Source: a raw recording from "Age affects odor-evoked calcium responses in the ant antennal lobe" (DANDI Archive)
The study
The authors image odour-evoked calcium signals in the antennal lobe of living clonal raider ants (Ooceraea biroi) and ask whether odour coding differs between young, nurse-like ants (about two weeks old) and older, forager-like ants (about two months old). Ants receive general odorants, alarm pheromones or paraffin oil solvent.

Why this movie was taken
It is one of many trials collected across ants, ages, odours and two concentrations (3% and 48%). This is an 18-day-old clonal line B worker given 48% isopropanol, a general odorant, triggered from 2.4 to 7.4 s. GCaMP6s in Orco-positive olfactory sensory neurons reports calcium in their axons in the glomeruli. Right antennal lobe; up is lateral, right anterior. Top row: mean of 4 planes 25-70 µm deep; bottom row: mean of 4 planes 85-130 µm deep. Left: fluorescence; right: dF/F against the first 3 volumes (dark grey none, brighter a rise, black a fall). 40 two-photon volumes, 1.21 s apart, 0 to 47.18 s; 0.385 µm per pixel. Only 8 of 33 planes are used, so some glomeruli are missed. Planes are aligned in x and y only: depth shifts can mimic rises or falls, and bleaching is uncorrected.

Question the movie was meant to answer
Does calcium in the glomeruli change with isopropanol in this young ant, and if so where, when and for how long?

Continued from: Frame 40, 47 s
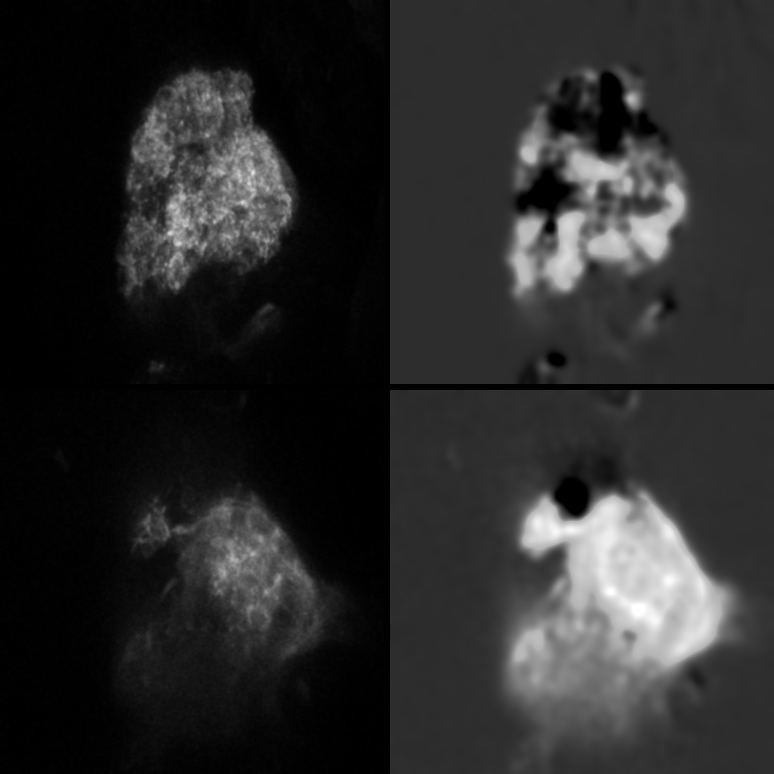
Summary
Orco-positive sensory neurons carry odour information from the antenna to glomeruli, where calcium entering their axon terminals brightens GCaMP6s. At 0 s the lobe is near rest. About a second after the 2.4 s trigger, one deep lateral glomerulus brightens; by 5-6 s much of the deep anterior lobe follows, and the shallow lobe rises by about a quarter. Both keep climbing after the nominal offset at 7.4 s, probably through lingering isopropanol or slow recovery of depolarised axons. The deep lobe levels off at more than five times above baseline from about 18 s, and the shallow lobe peaks near 150% above baseline at about 19 s, gaining most medially. From about 13 to 20 s the tissue also drifts in depth: the unlabelled patch fills and the resting glomeruli are gradually replaced. Both depths decline from about 24 s, as expected if calcium is being cleared, but remain partly raised. At 40 and 46 s the brain jumps for one volume and returns, so those late deep changes are movement. At 47 s the resting ring pattern is still missing, so displacement, besides calcium, separates the lobe from baseline.

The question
Very probably yes. Calcium rises first in a deep lateral glomerulus from 3.6 s, then from 4.8 s across the deep lobe and more weakly in the shallow lobe, with medial shallow glomeruli strongest later. The rise up to about 12 s is the best evidence, because the shallow glomeruli keep their resting pattern while the deep signal triples. After that, drift adds to the shallow change, although the deep plateau and decay are too large and smooth to be drift alone. The signal peaks at about 18-19 s, falls from about 24 s at both depths, and outlasts the pulse by more than 30 s; its true duration is unknown because recovery is incomplete and position alters late dF/F. Another isopropanol trial on this ant repeats the early lateral glomerulus and shows a smaller deep rise, about 95% above baseline near 11 s. Its alarm-pheromone trial shows no lobe-wide rise, which argues against a response to valve opening alone. Among two other young ants given isopropanol, one rises broadly and one by under 10%, so the broad component varies greatly. Without a solvent trial, isopropanol specificity is not proved.

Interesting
First, the earliest-responding glomerulus later falls below baseline while its posterior neighbour stays high. Slippage is plausible here because the tissue drifts, but in the other isopropanol trial the same glomerulus also sinks 20-30% below baseline with its ring in view. Suppressed firing after strong excitation could explain both; in moths, receptor neurons show only a brief inhibition after odour offset (PMC11449909), so a fall lasting this long would be unusual, and bleaching may add to it. Confidence is moderate that the fall repeats, low about its cause. Tracking it through all 33 planes with a calcium-insensitive marker would test it.

Second, the broad rise continues long after offset. Calcium in fly receptor axons can outlast the odour (PMC5960692), but this plateau could also mean lingering odour or nonspecific depolarisation at 48%. I am fairly sure the signal is prolonged, but unsure of its cause. Photoionisation measurements at the antenna, a 3% trial, solvent and Orco mutants would help separate these.

Third, the anterolateral border darkens at both depths at 40 and 46 s, then largely reverses. Similar jumps occur in this ant's other isopropanol and alarm-pheromone trials, so they need no particular odour. Intermittent muscle contraction could move the brain. Movement is very likely, muscle a guess; simultaneous muscle recording and a structural marker would test this.

